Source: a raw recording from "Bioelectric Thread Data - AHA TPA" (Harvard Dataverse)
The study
Bioelectric threads are fibrin threads seeded with human iPSC-derived cardiomyocytes, meant to carry excitation between pieces of heart tissue. The collection tests them under different fabrication and culture conditions.

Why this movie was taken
It is one of repeated trials on a single thread, unpaced or paced at 0.5-2 Hz, so trials are not independent samples. Cells are WTC-GCaMP6f cardiomyocytes with 5% cardiac fibroblasts, in RPMI/B27 (inferred from file names). Four panels show one field; channel identities are inferred. Top: voltage dye di-4-ANEPPS, raw (left) and -dF/F, 0-2% (right), dominated by motion and vibration and not a reliable voltage readout. Bottom: GCaMP6f calcium sensor, raw (left) and dF/F, 0-16.1% (right), brighter when calcium is higher. Change runs black-purple-orange-pale yellow against a running baseline (2 s top, 4 s bottom), lightly smoothed. Pacing site is logged as "top right"; the trigger records 11 pulses, first at 0.28 s, then every 0.769 s; a stimulus does not imply a response. 409 frames of 20 ms (averaged from 1 ms), 0-8.18 s, the whole recording; 60 µm per camera pixel, enlarged 2x. Motion is uncorrected; glow beside tissue may be scattered light. Use of a contraction blocker is not recorded.

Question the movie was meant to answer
When and where does calcium change along the thread during 1.3 Hz pacing, and how does this relate to the stimuli?

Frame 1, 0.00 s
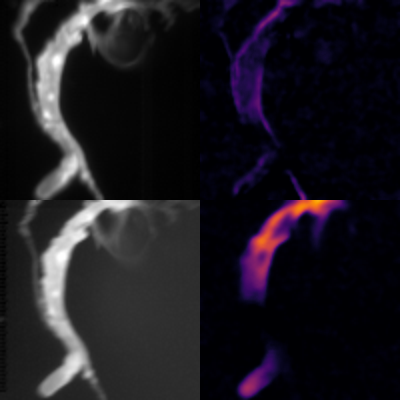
The thread is a fibrin scaffold populated by human iPSC-derived cardiomyocytes with a few fibroblasts, forming a curved band several millimetres long that leads down to a stubby side arm and a thinner strand. In coupled cardiomyocytes generally, an action potential passes from cell to cell through gap junctions, opens L-type channels and triggers sarcoplasmic reticulum release; SERCA and Na/Ca exchange then clear the calcium so the cells relax. GCaMP6f reports this cycle with some lag, and at 60 µm per camera pixel it shows groups of cells rather than single ones. Pacing at 1.3 Hz asks whether each pulse recruits the thread, and whether excitation crosses its whole length.

The thread is already active 0.28 s before the first recorded pulse. Calcium is raised along the upper arc, strongest near its upper end and fading down the body, and separately in the free end of the side arm, while the stretch between shows no rise above baseline. This activity therefore cannot be a response to the recorded train. It is probably left from unrecorded earlier stimulation; a spontaneous beat is possible but less likely, because two unpaced recordings of what looks like the same thread each show only one wave in 8 s. One frame cannot say whether these regions are rising or decaying, or whether the silent stretch is uncoupled or simply at another phase. The voltage panel's outlined edges suggest tissue movement and give no reliable activation order, although a fainter signal also fills the active part of the body.

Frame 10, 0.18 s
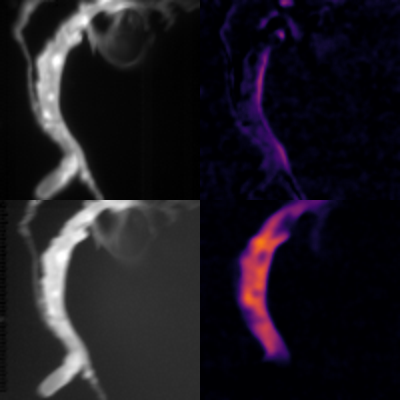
A calcium wave is travelling down the thread, so the earlier silent stretch was excitable tissue that the wave had not yet reached. The leading edge moves steadily from mid-body to the side-arm junction, while cells behind it keep brightening and those at the upper end already dim. This order fits excitation passing from cell to cell, with release at the front and SERCA and Na/Ca exchange clearing calcium behind it. At about 1 cm/s on the stated scale, or 2 cm/s if the panel spans the logged 12 mm field, conduction is slow compared with the roughly 9 cm/s reported for control iPSC-cardiomyocyte monolayers at 1 Hz (PMC7844414), perhaps because these cardiomyocytes are immature or sparsely coupled.

The side arm's signal fades to baseline before the new front arrives. Its calcium is therefore the tail of an earlier activation, probably the previous wave reaching the free end last. The wave comes from the logged pacing end, yet the first recorded pulse is still 0.1 s away. Unrecorded earlier pacing is the likelier explanation; a spontaneous source at that end remains possible.

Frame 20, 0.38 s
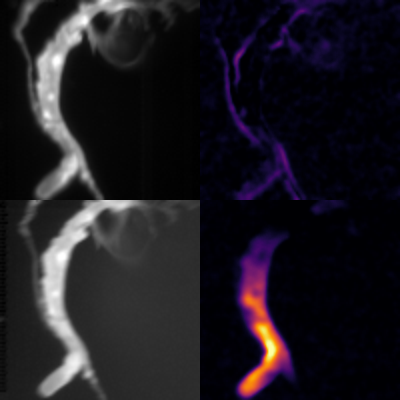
The wave enters the side arm and reaches its free end by about 0.32 s, so excitation crosses the junction. The arm, at baseline earlier, now carries strong calcium, while the thinner strand shows only a faint rise near its base, perhaps from few cardiomyocytes or scattered light. The fractional calcium rise is largest just above the junction, and the upper arc returns to baseline first, so recovery follows the order of activation. SERCA and Na/Ca exchange probably drive this.

A faint new rise appears at the far upper end at 0.38 s, about 0.1 s after the first recorded pulse. It lies toward the logged pacing end and may begin that pulse's response. The wave now in the arm was already well down the body at 0.18 s, so pulse one did not start it; an earlier, unrecorded pulse at the same rate would fit. Each site keeps its calcium raised long enough, and conduction is slow enough, for successive waves to coexist along the thread.

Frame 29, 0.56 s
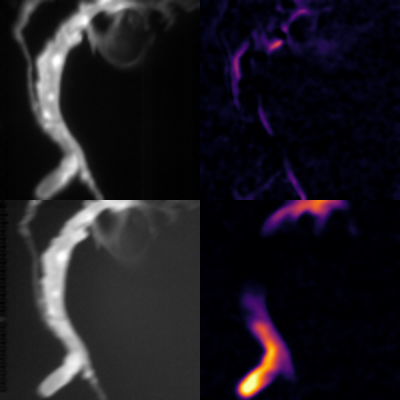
The thread now carries two calcium waves at once. The faint rise at the upper end has become a definite new wave, strengthening from 0.44 s and running down the arc toward the body at a speed similar to its predecessor's. Starting near the logged pacing end about 0.1 s after pulse one, it is probably that pulse's response, although one pairing cannot exclude a spontaneous source with a similar rhythm.

The older wave is ending. The body clears progressively downward, the cells above the junction pass their peak, and the arm's free end becomes brightest about 0.25 s after its activation. Cells higher in the thread take as long, about 0.3 s, to peak, so this is the general pace of the calcium signal rather than a delay peculiar to the arm; slow release and GCaMP6f lag could both contribute. With nothing beyond the free end to excite, the wave probably dies out there.

Between the waves, the upper body has returned to baseline. The new front is entering this stretch's upper edge, where the cells are evidently excitable again.

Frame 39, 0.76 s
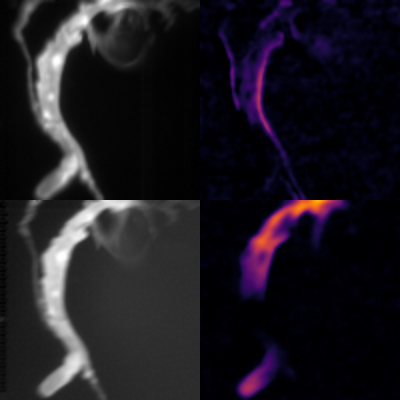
The second wave keeps travelling at a steady speed and has reached mid-body, so the cells there have recovered enough to fire again. Behind the front, calcium is still climbing in the upper arc and levelling off at the upper end, consistent with release outlasting the front's passage plus sensor lag. A small weak spot in the active body coincides with a bright spot in the raw image, so high resting fluorescence may be diluting the fractional change.

The first wave is nearly over: cells above the junction are almost back to baseline, and the arm's signal has roughly halved, probably through SERCA and Na/Ca exchange.

This pattern closely resembles that at 0 s, one pacing interval earlier. The repeat supports an unrecorded prior pulse, though a spontaneous rhythm of similar period remains possible. Meanwhile, the voltage panel's signal along the body's inner edge extends well beyond the calcium front. Contracting cells above may be pulling on tissue not yet activated, but vibration, or depolarisation running ahead of calcium, could also contribute.

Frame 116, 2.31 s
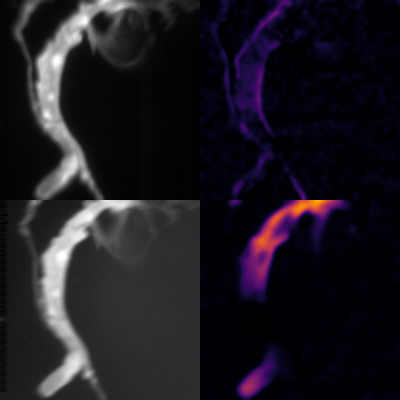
The thread is responding beat for beat to pacing, with no visible change in state. At 0.76, 1.54 and 2.31 s, each about 0.49 s after a pulse, the calcium front sits at the same mid-body position while the previous wave fades in the side arm. The newest wave appears faintly at the upper end by 1.92 s, about 0.1 s after pulse three, then runs down at the same steady speed. This stable phase favours 1:1 capture, though a spontaneous rhythm with the same period remains possible.

The wave before it crosses the junction and fills the arm by about 1.92 s. Travel from the upper end to the arm's free end takes about 0.67 s, so the front reaches that end roughly 0.1 s before the next wave appears above. Waves overlap in time because each site keeps its calcium raised for about 0.6 s; the arm has nevertheless cleared its calcium before each new front arrives.

The fractional rise is again largest around the junction and arm, and the upper weak spot persists. These are probably fixed local differences in cell content or resting fluorescence. Similar amplitudes at matched phases give no sign of alternans.

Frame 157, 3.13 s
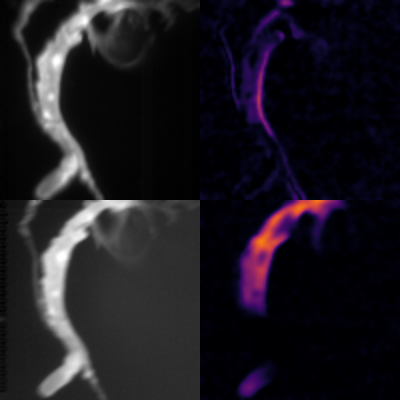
The thread completes another paced beat without changing state. The wave in mid-body at 2.31 s crosses the junction by 2.59 s with no obvious hold-up, then fills the arm by 2.73 s. The next wave is faintly present at the upper end by 2.73 s, about 0.14 s after pulse four, and follows the same path. Its front at 3.13 s is slightly lower than at 2.31 s because it is seen about 0.05 s later after its pulse; steady conduction accounts for the extra distance.

The upper end's previous signal is nearly gone by 2.59 s, leaving little time at baseline before it rises again. Faster pacing might therefore begin the next transient before clearance finishes.

A second weak spot in mid-body also matches a bright spot in raw fluorescence, strengthening the dilution explanation. A slender branch near the upper end rises and fades with each wave, and its rise moves outward, reaching the tip nearly 0.2 s after the base. Scattered light from the upper end would rise at the same time along it, so the branch probably contains coupled cardiomyocytes of its own.

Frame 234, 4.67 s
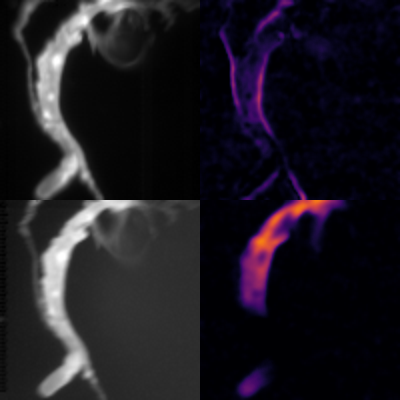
The thread has completed two more paced beats and remains in the same functional state. At 3.13, 3.91 and 4.67 s, about 0.55 s after pulses four, five and six, the calcium front reaches almost exactly the same place in mid-body, with the same fading remnant in the side arm. An independent pacemaker would have to match the 0.769 s interval to within about a percent, so 1:1 capture is increasingly likely. Steady conduction and unchanged transient size give no sign of failing excitability or alternans. Slow diastolic calcium drift could still be hidden by the running baseline.

Tissue near the upper end spends most of each cycle with raised calcium, clearing only briefly at about 4.19 s before rising again by 4.29 s.

The voltage panel differs between 3.13 and 4.67 s despite matching calcium, notably along the outer strand and arm edges, suggesting vibration unrelated to the beat. The body's inner edge recurs at both times, so some pull from contraction may be mixed in.

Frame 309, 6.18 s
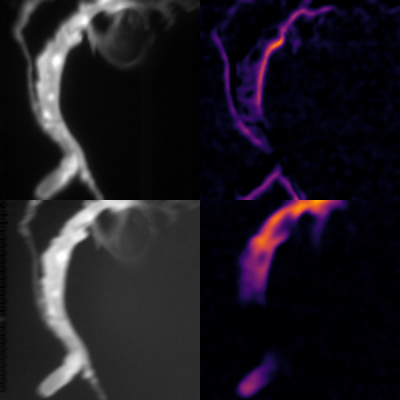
The thread carries two more beats, probably the responses to pulses seven and eight, in the same functional state. At 5.41 and 6.18 s, each about 0.52 s after its pulse, the front and fading arm signal nearly coincide. Relative to 4.67 s, the front is slightly higher because it is seen roughly 0.03 s earlier after its pulse, as steady conduction would predict. The next wave is absent at 5.69 s and faint by 5.79 s, about 0.13 s after pulse eight, so lag and 1:1 relation hold.

At 5.51 s the front appears to lead along the inner edge of the curve. Cells there reach half their peak only about 0.01 s before those on the outer edge at this level, and the weaker outer signal exaggerates the lead; higher, where the body bends most, the inner side leads by up to 0.08 s. Excitation may be taking the shorter inside path, although uneven cell density or coupling could do the same.

Bright voltage-panel edges switch from the outer side at 5.41 s to the inner side at 6.18 s despite matching calcium, so vibration independent of the beat contributes strongly. A fainter signal filling the active body is similar at both times and therefore seems tied to the beat.

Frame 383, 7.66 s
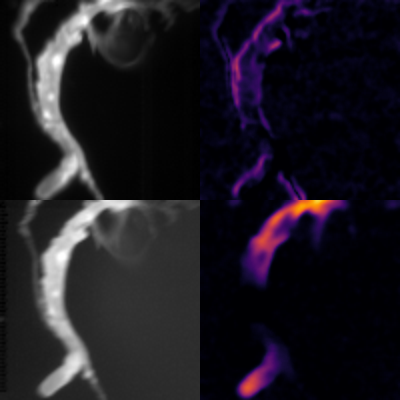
The thread carries two more paced beats, still probably 1:1. At 6.90 and 7.66 s, about 0.46 s after pulses nine and ten, the mid-body front and the fading arm signal match closely. Compared with 6.18 s, the front is higher and the arm retains more calcium because this phase is about 0.06 s earlier; the tissue has not changed state.

At 7.28 s the upper end is at baseline. Calcium is clearly rising there by 7.38 s, so release again starts within 0.2 s of a pulse.

The visible front advances about a quarter faster from 7.00 to 7.10 s than over the previous 0.1 s. The gain is concentrated in one short stretch just above the junction, which the wave crosses at about twice the speed seen in mid-body. Conduction is therefore uneven, perhaps from better coupling or alignment there. The fractional rise also jumps at this stretch, but timing the steepest rise, which does not depend on size, gives the same difference.

A faint signal on the outer strand at 6.90 s changes place by 7.66 s, suggesting movement rather than a conducted response.

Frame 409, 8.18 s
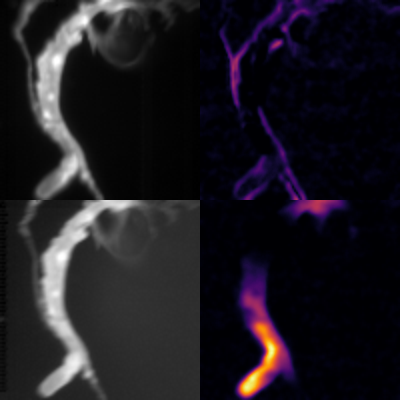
The thread completes its response to pulse ten and begins a similar wave about 0.13 s after pulse eleven, visible faintly at the upper end by 8.10 s and clearly by 8.18 s. The earlier wave enters the side arm around 7.9 s, reaches its free end by about 8.0 s and strongly raises calcium there by 8.18 s, while the upper arc recovers. Travel along the thread therefore takes about 0.67 s, a little less than one pacing interval; counted from the pulse, the free end starts to respond after about 0.8 s, close to the next pulse.

The front again speeds up just above the junction. Its recurrence supports a fixed local difference, perhaps coupling or alignment. The free end clears its last trace only after 7.84 s, shortly before refilling, so its baseline pause is as brief as the upper end's, about 0.15 s.

Across the recording, constant timing supports 1:1 capture and shows no conduction failure or alternans in any complete beat. A rate change or pause within the recording would be needed to exclude a matching spontaneous rhythm from this movie alone, and pulse eleven's full transit falls after the recording.

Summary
The thread behaves as an electrically coupled strip of iPSC-derived cardiomyocytes. Its calcium waves enter at the upper end, from the pacing side, and run down the arc, across the junction and into the side arm. Known cardiac physiology would explain each wave as cell-to-cell excitation through gap junctions, calcium release at the front, and clearance by SERCA and Na/Ca exchange behind it.

At 0.00 s a wave was already in mid-body, before the first recorded pulse, and it filled the arm by about 0.38 s. The next appeared at the upper end by 0.38 s and coexisted with its predecessor at 0.56 s. This cycle then repeated: 0.00, 2.31 and 6.18 s look nearly identical. Every site keeps its calcium raised for about 0.6 s (0.4 s at half height), peaks about 0.3 s after onset, and has only about 0.15 s at baseline before the next beat. At 8.18 s one wave fills the arm while another starts. No beat is dropped and no alternans is evident.

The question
Largely answered for calcium. It rises first at the upper end, toward the logged pacing site, about 0.11 s after each pulse. The wave then takes about 0.67 s to travel to the arm's free end, which begins to rise about 0.8 s after the pulse and reaches half height at 0.85 s. Mean speed is about 1 cm/s at the stated 60 µm per camera pixel, or 2 cm/s if the panel spans the logged 12 mm field. One wave in the lower body precedes any possible response to pulse one; ten follow in step with pulses one to ten, and pulse eleven's is seen only starting.

This movie alone cannot exclude a spontaneous rhythm of the same period, but other trials of what looks like the same thread make it very unlikely. At 1.0 and 1.1 Hz the waves follow the new interval with similar delay, and also begin before the recorded train. Without pacing, two 8 s recordings each show one wave, starting in mid-body. So 1:1 capture is strongly supported, and the first wave probably answered an unrecorded pulse. Voltage timing is not reliably answered.

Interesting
1. Conduction is slow and uneven. Its speed roughly doubles over a short stretch just above the junction. In the unpaced trials, spontaneous waves pause at the entrance to this stretch, by about 0.1 s in one and over 0.3 s in the other, so a poorly coupled zone may sit beside better coupled tissue; moderately sure. Travel time also grows from 0.59 to 0.64 to 0.67 s at 1.0, 1.1 and 1.3 Hz. Slowing at faster rates is known in iPSC-cardiomyocyte layers (PMC7844414, PMC9830584), though trial order could contribute here. Test with finer activation maps, reversed pacing, randomised rates, and connexin-43 and actinin staining.

2. The junction and side arm show the largest fractional rises, but their resting fluorescence is lower and their absolute change is similar to that of the body. Lower resting signal is therefore a better explanation than larger release, and the arm peaks no later after activation than other sites; moderately sure. Test with a ratiometric calcium dye and cell-density imaging.

3. The voltage panel mixes sources. Its edges combine a beat-linked part, probably contraction, with vibration near 2.9 Hz. A fainter signal inside the body repeats almost purely with the beat, travels the same way and reaches half height about 0.1 s before calcium does. It could be depolarisation, but movement is not excluded; low to moderate confidence. Test with motion tracking, with and without blebbistatin.

